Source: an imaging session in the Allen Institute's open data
# A motor cortex neuron that is excited by the spout it moves and silenced by the water it earns

When a mouse is rewarded for the activity of one neuron, that neuron is expected to become more active. In this session there was no lasting rise. The chosen cell produced about 12 bursts a minute before it controlled anything, and about 12 a minute afterwards. The mouse still won half its trials.

Two other properties of the cell shaped the task. First, a movement of the water spout often excited it about a third of a second later, whichever cell had commanded the movement. Second, water silenced it for about eight seconds, longer than the wait for the next trial. The cell therefore worked inside a fast, weak loop that fed its output back to it and a slow loop that shut it down. The slow loop probably explains why the mouse did worse after a success than after a failure.

## The cells and the task

Layer 2/3 of motor cortex combines sensory input with signals from other motor regions and feeds the deeper layers that send commands to the body. Here 30 hand-picked cells were followed 125 µm below the surface of primary motor cortex, in a five-month-old female mouse held by the head. She carried the red calcium indicator jRGECO1a, which in such Thy1 lines labels mainly excitatory pyramidal neurons (Dana and colleagues, 2018, PMC6181368). Activity is given as ΔF/F, the percentage rise in fluorescence above baseline, and differences in ΔF/F are given in points. A burst means a calcium transient well clear of the noise. Single spikes were not resolved.

Each trial began with the spout withdrawing and a sound cue. When the "conditioned" cell reached roughly twice its baseline brightness, a motor stepped the spout towards the mouth, about 0.1 s later. Brighter signals made the steps come faster. Nine steps of 0.7 mm within ten seconds made a hit, and the next lick released water. Otherwise the trial was a miss. The spout then stayed where it was, disconnected from the cell, for about five seconds.

The experimenters first tried two other cells, for three and ten trials. They then gave a third cell nine easy trials, all rewarded, and raised its threshold. The findings mainly concern the 86 complete trials that followed over 20 minutes. Any training on earlier days is unknown. There is no record of pupil size or limb movement, so arousal and posture remain open explanations throughout.

## 1. Being in control brought no lasting rise in bursting

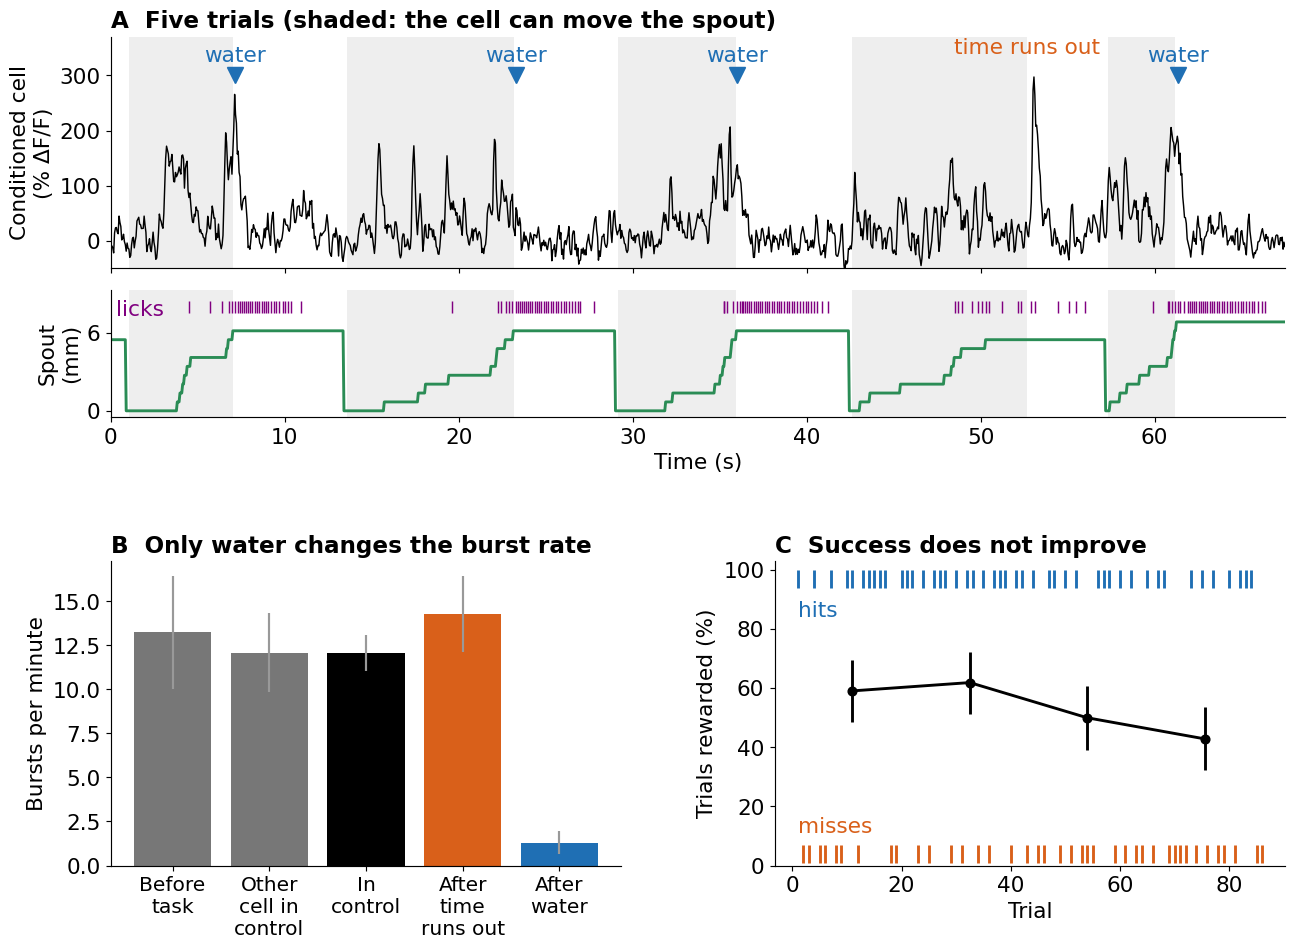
*Five example trials, burst rates in five conditions, and success across the session. Error bars and shaded bands in all figures are standard errors.*

The conditioned cell was the most frequent burster of the 30. Its 203 bursts typically lasted 0.9 s and peaked at 138% ΔF/F. It produced 13 a minute during a 77 s rest before the task, 12 while another cell drove the spout, and 12 while it drove the spout itself. In the pause after a miss, when bursts achieved nothing, it produced 14 a minute. No sound marked the deadline, and the rest of the field largely ignored it. The cell's mean activity even rose afterwards, from 26% to 38% ΔF/F, perhaps because misses were its quiet trials.

The mouse won 46 of 86 trials, taking a median of 7.5 s. Success in successive quarters was 59%, 62%, 50% and 43%. The cell's activity showed no overall trend across trials (rank correlation −0.07), and its baseline brightness fell by only 5%.

Across 78 sessions of a closely related protocol, the conditioned neuron's response roughly doubled and hit rates rose by about 23 percentage points (Daie and colleagues, 2026 preprint, PMC12991118). That study considered only the first 40 trials, and over that span some learning may have occurred here too. Success went from 40% in the first ten trials to 67% in the next thirty, and bursts from 10 to 15 a minute. But the gain in success could be chance (p = 0.16), and the remaining trials fell back to 48% and 11 a minute. Bursts were somewhat larger in the task than at rest (138% against 114%). Still, the simplest reading is that the cell's existing activity paid for most of the water.

## 2. The spout's movement excited the cell that moved it

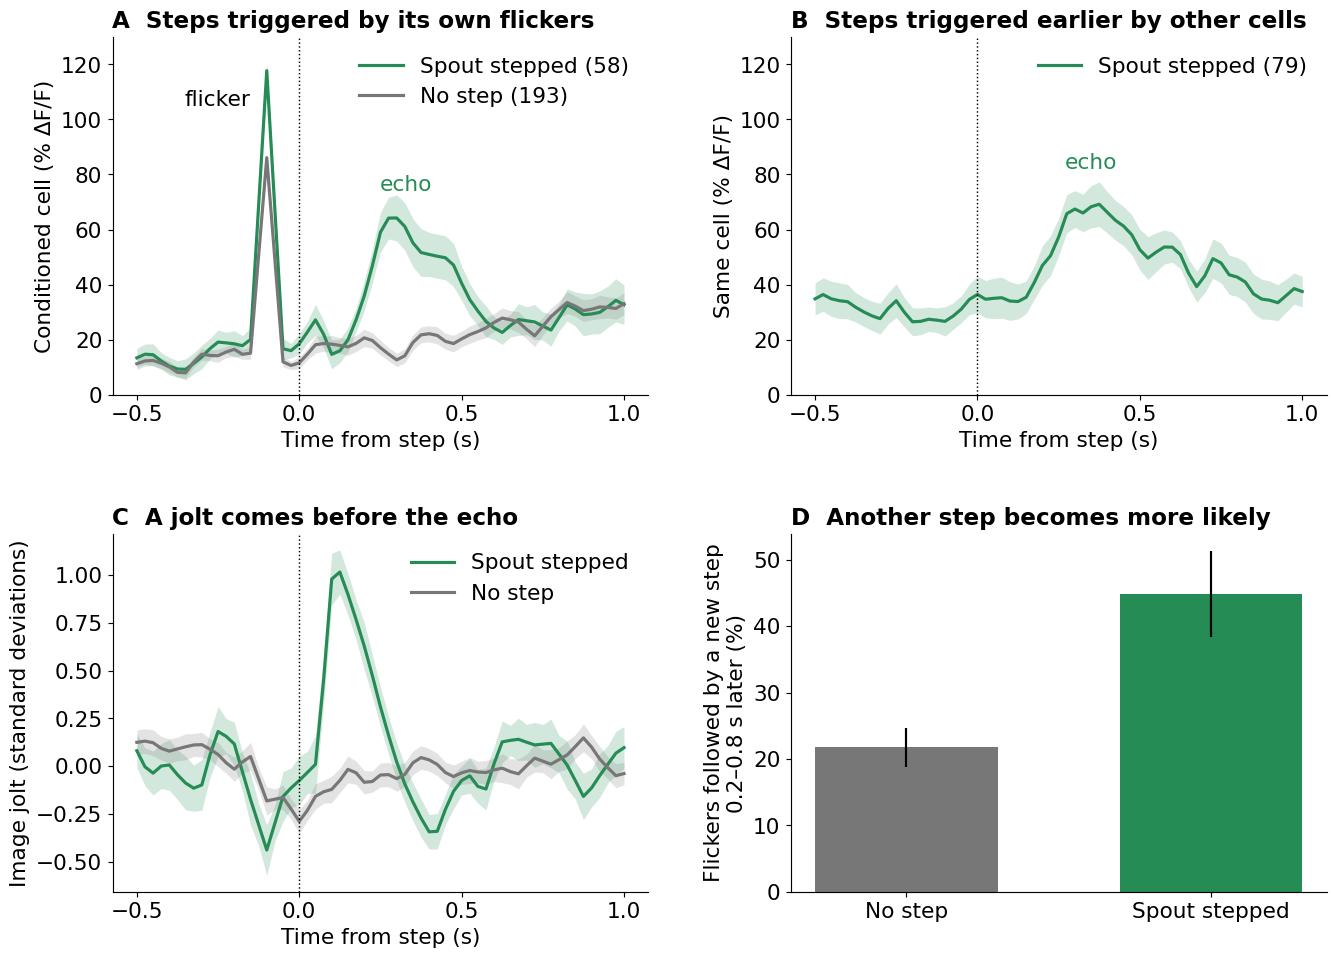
*The cell rose after a step, whether its own flicker (A) or another cell (B) had triggered it. Steps after flickers also brought a jolt of the image (C) and a higher chance of another step (D). Grey traces are aligned to when a step would have come.*

In a closed loop it is hard to tell whether a cell drives the device or the device drives the cell. Measurement noise offered a way to separate the two. The cell's signal sometimes flickered up to threshold for an instant and fell straight back, too quickly for a real burst. Some flickers tripped the motor and others, usually smaller, just failed to.

After 58 such steps, the cell rose to an average of 53% ΔF/F between 0.2 and 0.5 s later. After 193 flickers that moved nothing, it averaged 19%. This echo of about 35 points (95% interval 22 to 48) began at about 0.2 s and peaked near 0.3 s. It appeared in both halves of the session, and also when the tongue was not touching the spout. Allowing for flicker size and preceding activity left 33 points.

The cell answered the spout before it had any control over it that day. Across 79 steps triggered earlier by the two other cells, it rose from 30% to 62% ΔF/F with much the same delay (p < 0.001). The rest of the field rose by only about 4 points. The echo therefore needs no preceding flicker, and it was not learned during these trials.

Its effect on the spout was modest. A new step followed within 0.2 to 0.8 s in 45% of cases after a step, against 22% without one. Each step thus brought about 0.3 extra steps, far too few to sustain an advance. By two seconds no gain was detectable (1.5 further steps against 1.4).

The route probably runs through the senses or the body. About 0.15 s after a step, some cells abruptly brightened while others dimmed, a pattern too brief for calcium and typical of a jolt of the tissue. The mouse may have flinched. The echo is unlikely to be that optical disturbance: it came later, lasted longer and survived correction for motion.

Jolts that occurred with the spout still were followed by a burst in 9 of 33 cases, three times the chance rate, so the cell may be tied to body movement. Against this, only 7% of its bursts came with a clear jolt, and larger jolts did not give larger echoes. A direct response to the sound or touch of the spout fits too. In the published apparatus, a pole on the spout gives the whiskers feedback about its position.

## 3. Water silenced the cell for about eight seconds

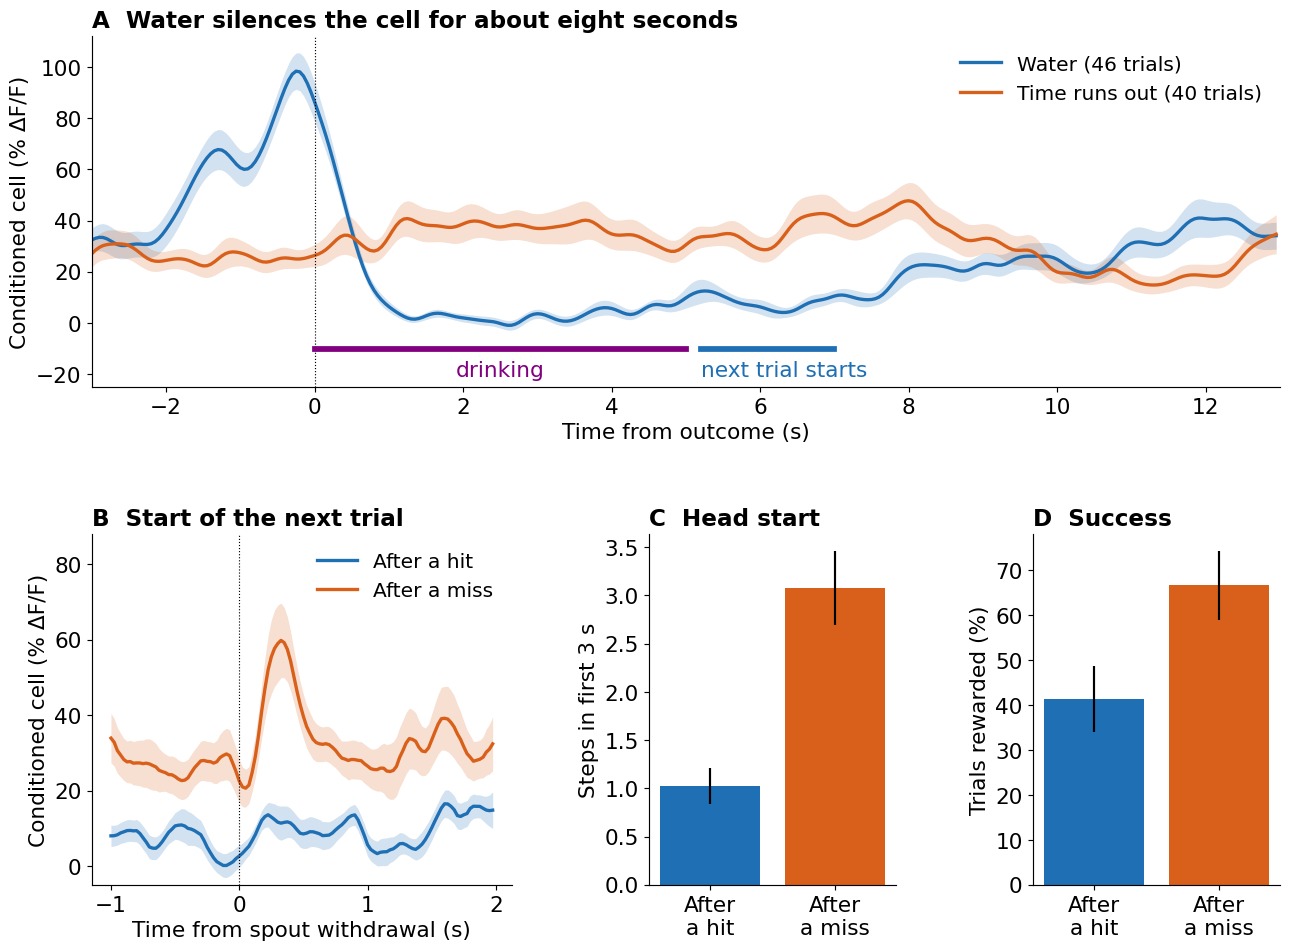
*The conditioned cell after water and after a miss, and the effects on the next trial. The drinking bar ends where the lick record usually stops.*

The cell peaked about 0.2 s before water, as the task requires. One second after water it was back at baseline. Over the next four seconds it produced 1.3 bursts a minute, about a tenth of its rate after a miss. Its mean activity during drinking was 3% ΔF/F, against 37% in the pause after a miss. Recovery began around eight seconds, and the next burst came a median of 10.7 s after the water.

Fatigue explains little of this. After 45 similarly large bursts that earned nothing, the cell continued at about 11 bursts a minute. Tongue contact alone did not silence it either. After misses it averaged 33% when the mouse licked the dry spout and 39% when she did not, although dry licking was much slower than drinking. The cell also fell quiet after five of the six rewards earned earlier by other cells. The silence therefore seems to belong to drinking, whichever cell earned the drink.

Brain motion is a more serious rival. The tissue shifted about 0.5 µm sideways during drinking, with a similar time course, and movement in depth was not measured. Correcting for motion removes between a third and 60% of the drop in mean fluorescence, depending on how the correction is estimated. But the troughs of the signal sank by only about 10 points, too little to hide bursts that more than double a cell's brightness. The eight bursts large enough to detect within seven seconds of water were nearly full size (123%).

A likely mechanism is a change of behaviour. The mouse settles to drink, and the movement or alertness that may normally drive this cell stops. Active local inhibition is also possible, and calcium signals cannot separate it from lost excitation.

## 4. The silence carried into the next trial and cost rewards

The next trial began 5.2 to 7.0 s after water, before the cell had recovered. After a miss, the start of a trial raised its activity by 29 points within half a second, with timing much like the echo of a step. After a hit, the rise was 5 points and not distinguishable from zero. The gap was similar, though less certain, when the cell was quiet beforehand in both cases. The image still jolted as the spout withdrew after hits, though more briefly, so the mouse may also have moved less.

In the first three seconds of a trial, the spout advanced 3.1 steps after a miss but only 1.0 after a hit (p < 0.0001). That gap appeared in both halves of the session. The mouse went on to win 26 of 39 trials after a miss (67%) and 19 of 46 after a hit (41%). Shuffling the trial order gave a difference this large 2% of the time. Wins that followed a hit were also slower, 8.1 s against 6.5 s.

The fluorescence of the other 29 cells in the first second of a trial identified the previous outcome in 78% of held-out trials, against about 51% by chance, and this faded after about six seconds. The lingering shift of the tissue identified it just as well (82%), so the signal may be optical rather than neural.

None of this requires a memory of success. The mouse was usually still licking five seconds after water, when the lick record paused, and she may have been finishing her drink as the next trial began. The suppression also had limits: ten noise-triggered steps that fell early in trials after a hit, within ten seconds of water, evoked a near-normal echo. The probable cause of the alternation is simply that trials restarted faster than the animal and the cell recovered.

## 5. The cell belonged to a group that drinking turned down

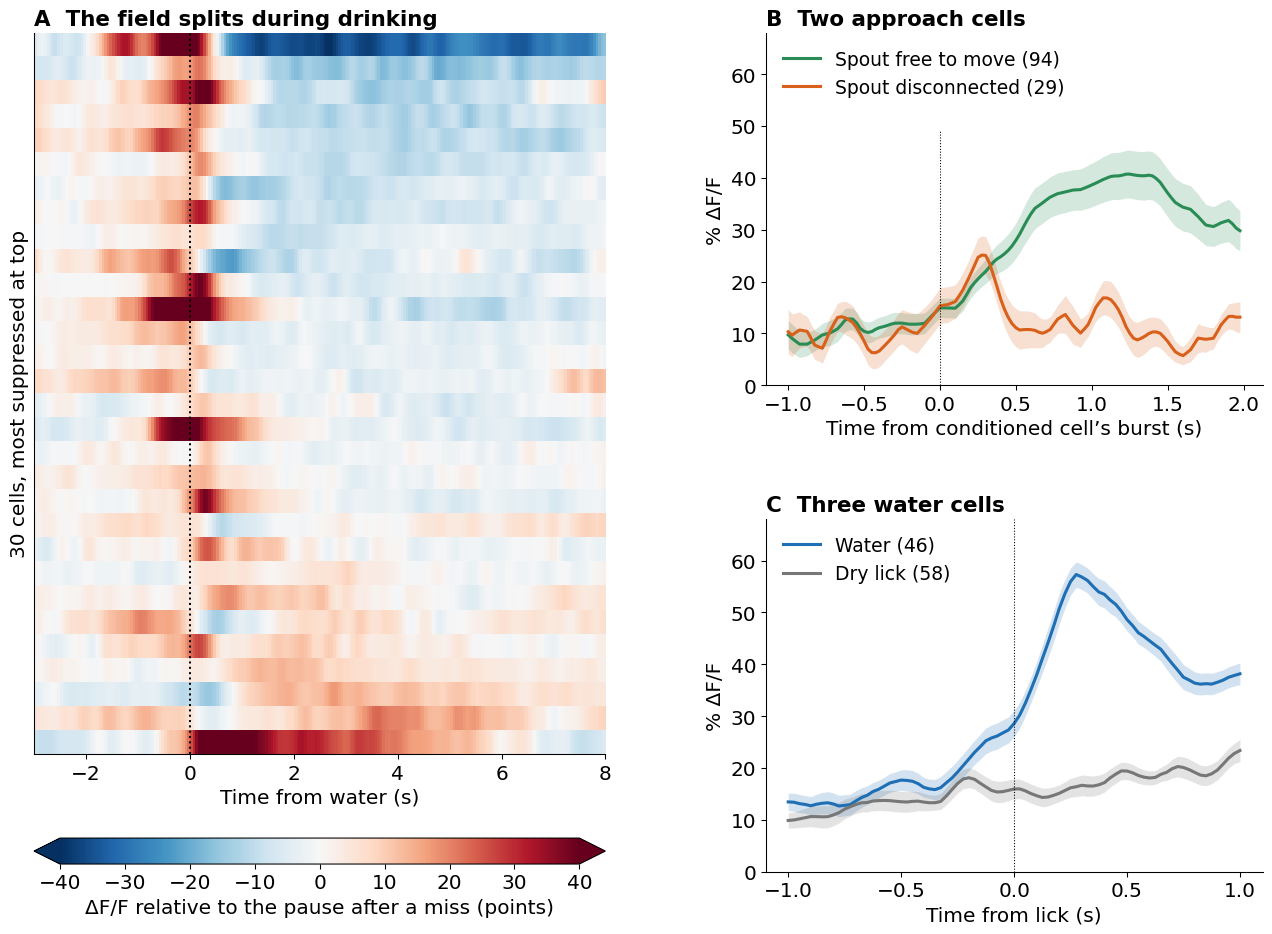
*Left: all 30 cells around the time of water, with the conditioned cell in the top row. Right: two cells that followed the spout's approach and three that responded to water.*

The conditioned cell did not burst alone. Even with the spout disconnected, 8 of the other 29 cells rose with it, peaking within about 0.15 s of its peak. Their rises were modest, 6 to 29 points against its 112. Because the spout was still, this shared activity cannot be feedback from the device. Common input is the likeliest source, and stray fluorescence from surrounding fibres may add to the smaller rises.

Drinking split the field. Compared with the pause after a miss, 15 cells were less active and 8 were more active. The pattern was nearly identical in the two halves of the session (correlation 0.93). The conditioned cell fell furthest, by 35 points, while the others fell by 3 to 15.

The more closely a cell followed the conditioned cell away from rewards, the more drinking suppressed it (rank correlation 0.68). This suggests that drinking turns down a functional group to which the conditioned cell happens to belong. A uniform background signal cannot explain the split, which survived removing the signal common to the field. The count of suppressed cells is less secure. A moderate motion correction left 12 and the harshest left 3, always including the conditioned cell.

## 6. Two cells followed the approach of the spout and stopped at water

Several cells behaved differently according to what a burst achieved, and two stood out. Between 0.6 and 1.5 s after a burst of the conditioned cell, they rose by 28 points if the spout was free to move and by 1 point if it was disconnected. They still rose by 21 points in advances that brought no immediate water. The conditioned cell's bursts were about the same size whether or not the spout could move, so a direct connection from it would not explain their late activity.

They were most active once the spout was within reach. The tongue usually made first contact after five of the nine steps, and on hits this was a median of 1.7 s before water. The two cells rose by about 39 points in advances accompanied by licking and about 10 in advances without it. They were halfway up at around first contact, half a second after the conditioned cell.

Yet they were not simple licking cells. They averaged 74% ΔF/F just before water and 10% during drinking, while the lick rate rose from 3.5 to about 6 a second. They may drive the effort of reaching for a spout that is nearly close enough, or they may signal that water is imminent. This session cannot separate those ideas.

## 7. Three cells marked the arrival of water

As the approach cells fell, three others rose sharply. They gained 31 points after the lick that released water, against 2 points after a dry lick that also closely followed a step. They peaked 0.25 to 0.4 s after the valve opened, and the contrast held in both halves of the session. Like the approach cells, they were barely affected by image jolts.

Two of the three responded mainly at the start of the drink. The third stayed active through it, averaging 42% ΔF/F against 16% after a miss, and was the conditioned cell's clearest opposite.

These cells need not encode reward value. Water came with the opening of a valve, fluid on the tongue and a tripling of lick rate relative to dry licks. Movement-related activity is known to be widespread in the mouse brain and strongest near motor structures (Nature Neuroscience, 2025, PMC12779545). The probable driver is the sensation or the act of starting to drink.

## What the circuit seems to be doing

In this one mouse, a small patch of superficial motor cortex passed through a regular sequence. The conditioned cell and its partners burst while the mouse waited, and the spout's steps excited the conditioned cell again. Approach cells joined as the tongue reached the spout. Water recruited a third set, returned the approach cells to baseline and suppressed the first group. The next trial often began before that state had ended.

The mouse had also received a viral injection whose position suggests the noradrenergic locus coeruleus, and the task program reserved about 2.5 s for blue light after every trial. The records do not show whether any light was delivered. That period overlaps the pauses compared here, but it followed hits and misses alike and began after water had already silenced the cell, so it cannot have started the silence. Nothing here measures noradrenaline.

One guess follows from these results. A cell's existing responses to the apparatus and to drinking may decide how well it works as a controller, before any learning takes place. If so, a silent, untouchable spout should weaken the echo, and a few more seconds between trials should remove the penalty for success.

